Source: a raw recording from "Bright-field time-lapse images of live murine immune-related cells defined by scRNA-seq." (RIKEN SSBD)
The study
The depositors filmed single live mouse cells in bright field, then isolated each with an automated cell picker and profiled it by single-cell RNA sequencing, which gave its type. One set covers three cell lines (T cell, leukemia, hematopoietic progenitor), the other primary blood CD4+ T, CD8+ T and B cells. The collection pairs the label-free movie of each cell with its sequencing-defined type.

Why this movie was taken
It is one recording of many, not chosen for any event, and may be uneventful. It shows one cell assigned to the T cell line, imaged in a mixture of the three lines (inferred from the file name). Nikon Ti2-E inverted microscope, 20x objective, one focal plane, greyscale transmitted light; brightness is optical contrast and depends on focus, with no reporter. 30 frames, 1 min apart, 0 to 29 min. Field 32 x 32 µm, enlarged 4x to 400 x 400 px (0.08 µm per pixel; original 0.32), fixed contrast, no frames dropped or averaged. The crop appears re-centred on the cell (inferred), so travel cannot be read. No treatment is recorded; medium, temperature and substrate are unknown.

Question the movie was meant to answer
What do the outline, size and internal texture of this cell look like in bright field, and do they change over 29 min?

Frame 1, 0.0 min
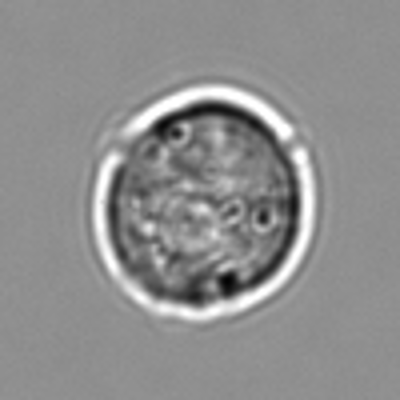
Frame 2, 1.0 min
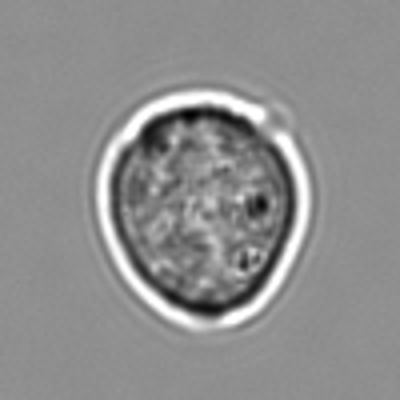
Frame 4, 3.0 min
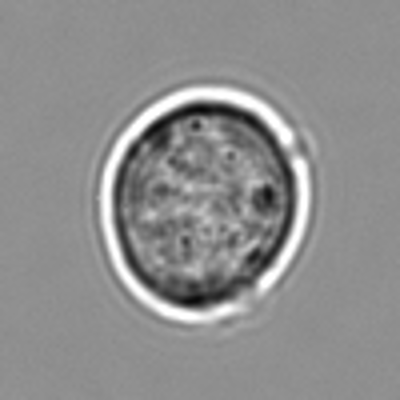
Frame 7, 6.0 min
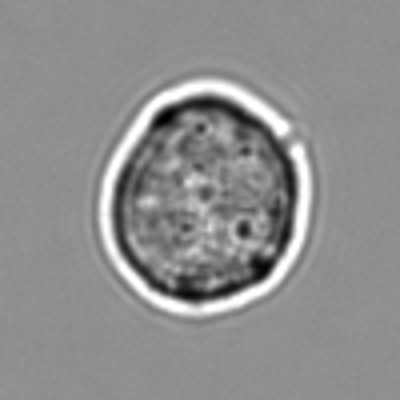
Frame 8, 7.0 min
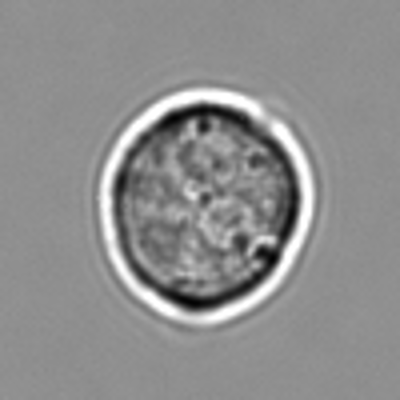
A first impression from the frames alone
An unusually large cell for its assigned line, beyond a simple doubling in volume. From my earlier measurement: about 17 µm across the bright rim against about 11-12 µm for three other filmed cells of this line. If all are near-spherical, that is roughly a threefold volume difference, more than the twofold range expected between newborn and dividing cells. Inference: it may be polyploid, arrested late in the cell cycle, swollen, or wrongly assigned in the three-line mixture. The paired transcriptome makes this directly testable. The comparison sample is very small.

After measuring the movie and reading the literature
A large T-line cell, but not threefold
One filmed mouse T-line cell really is larger than the three others we could compare, but the claimed threefold volume excess came from measuring across an out-of-focus halo; like for like it is roughly 1.5 to 2.3 times larger, and why is untested.

The tests that would explain this cell cannot be run here: there is no DNA signal, no height, no transcript count, and only three other cells of the line to compare. What follows is about size alone.

The cell is large. It is the largest of four T-line cells measured, with a rim peaking at 16.9 µm and an inner rim edge at 15.7 µm, steady over all 30 frames. The three others peak at 12.1-12.9 µm. No sign of a change of scale or of duplicated frames was found.

The threefold figure does not survive. The main cell is imaged out of focus, with a broad bright halo; the others are near focus, with a thin or dark rim. In simulated bright-field spheres, defocus pushes the outer contour outward by micrometres but moves the inner dark-to-bright crossing little. The reader's 17 µm is the rim peak, whereas 11-12 µm matches the comparators' inner edge, so two different edges were probably compared. The raw single-plane focus, not averaging or cropping, could thus have produced most of the excess. A simulated cell that truly is threefold larger is recovered by the inner edge, so the method could have confirmed the claim.

Two corrections bracket the real difference. With simulated offsets, the volume ratios are 1.8, 1.45 and 2.1. With the same inner edge in bright-rim sectors of the real images they are 2.06, 1.69 and 2.29. The second was run as a check and moved against my first reading: two of three comparators are exceeded by slightly more than twofold. A wider condenser aperture than assumed would raise the first set to about 1.8-2.8. No corrected value reaches three. So the excess is about a doubling, with 'beyond a doubling' neither established nor firmly excluded.

Mouse lymphoid cells double between birth and division, and cultured cells are reported to vary typically over twofold (PMC7355023). In toy populations, the largest of four exceeds 1.75 times the mean of the rest in 2-17% of draws, and 1.97 times in 0.1-8%. The cell is therefore unusual but can be ordinary, and it was picked out for its size afterwards. A late-cycle cell is the simplest explanation, by inference. Tetraploidy, G2 arrest, flattening, prior swelling or a wrong label remain untested; none has positive evidence.

No source paper was found. The nearest opened study weighed then sequenced single mouse lymphoid cells and found late-cycle genes in heavier ones (PMC6260722). Nothing is left as new beyond one large cell. The deciding check is its cell-cycle score beside the inner-edge sizes of all T-line cells in the collection.

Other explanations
Each is untested, since no DNA, height or transcript data are available. 1) Polyploid or G2-arrested (about 15%): not excluded; a 1.5-2.3-fold volume fits a 4N cell cycling or not; no positive evidence in the images. 2) Flattened, so area overstates volume (about 6%): height unmeasured; a flattened simulated sphere gives nearly the same inner crossing, so this assay cannot see it. 3) Swollen or dying (about 6%): diameter steady over 29 min speaks against swelling during filming, not before it. 4) Wrong label or two-cell pick (about 7%): one smooth outline with no second cell or furrow in the frames viewed; the label cannot be checked. 5) Scale difference between plates (about 1%): noise cut-off similar, which argues against different resampling only.

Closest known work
PMC6260722 (opened), nearest: single mouse L1210 and FL5.12 lymphoid cells weighed, then sequenced; heavier cells express more late-cycle genes. Same: size paired with the same cell's transcriptome. Differs: buoyant mass, other lines, hundreds of cells. PMC7355023 (opened): cultured cells typically vary over a twofold range; drug-induced polyploid L1210 reach 4,000 pg and >32 µm. Differs: polyploidy induced. PMC12974516 (opened): L1210 divisions deviate about 3% from symmetric. PMC7655825 (opened): SCOPE-seq2 links image size features to scRNA-seq; fluorescence, glioblastoma. Left as new: nothing beyond one large cell.

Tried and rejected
Outer area and rim-peak diameter as size measures: both grow with defocus in simulation. All-sector inner crossing for the comparators: unstable near focus (scatter 0.4-0.55 µm); replaced by bright-rim sectors only, which cover 82% of the main cell's rim but only 36-59% of the comparators'. First calibration run crashed at exact focus and was repeated without it. On the other side of focus the inner-crossing rule fails in simulation, so it applies only to bright-rim cells. Leukemia and progenitor movies as size references: cell cut by the crop, or irregular. Growth during the movie: none beyond about 0.2 µm. Narrowed after checking: 'below a doubling' became 'about a doubling' because of a check.

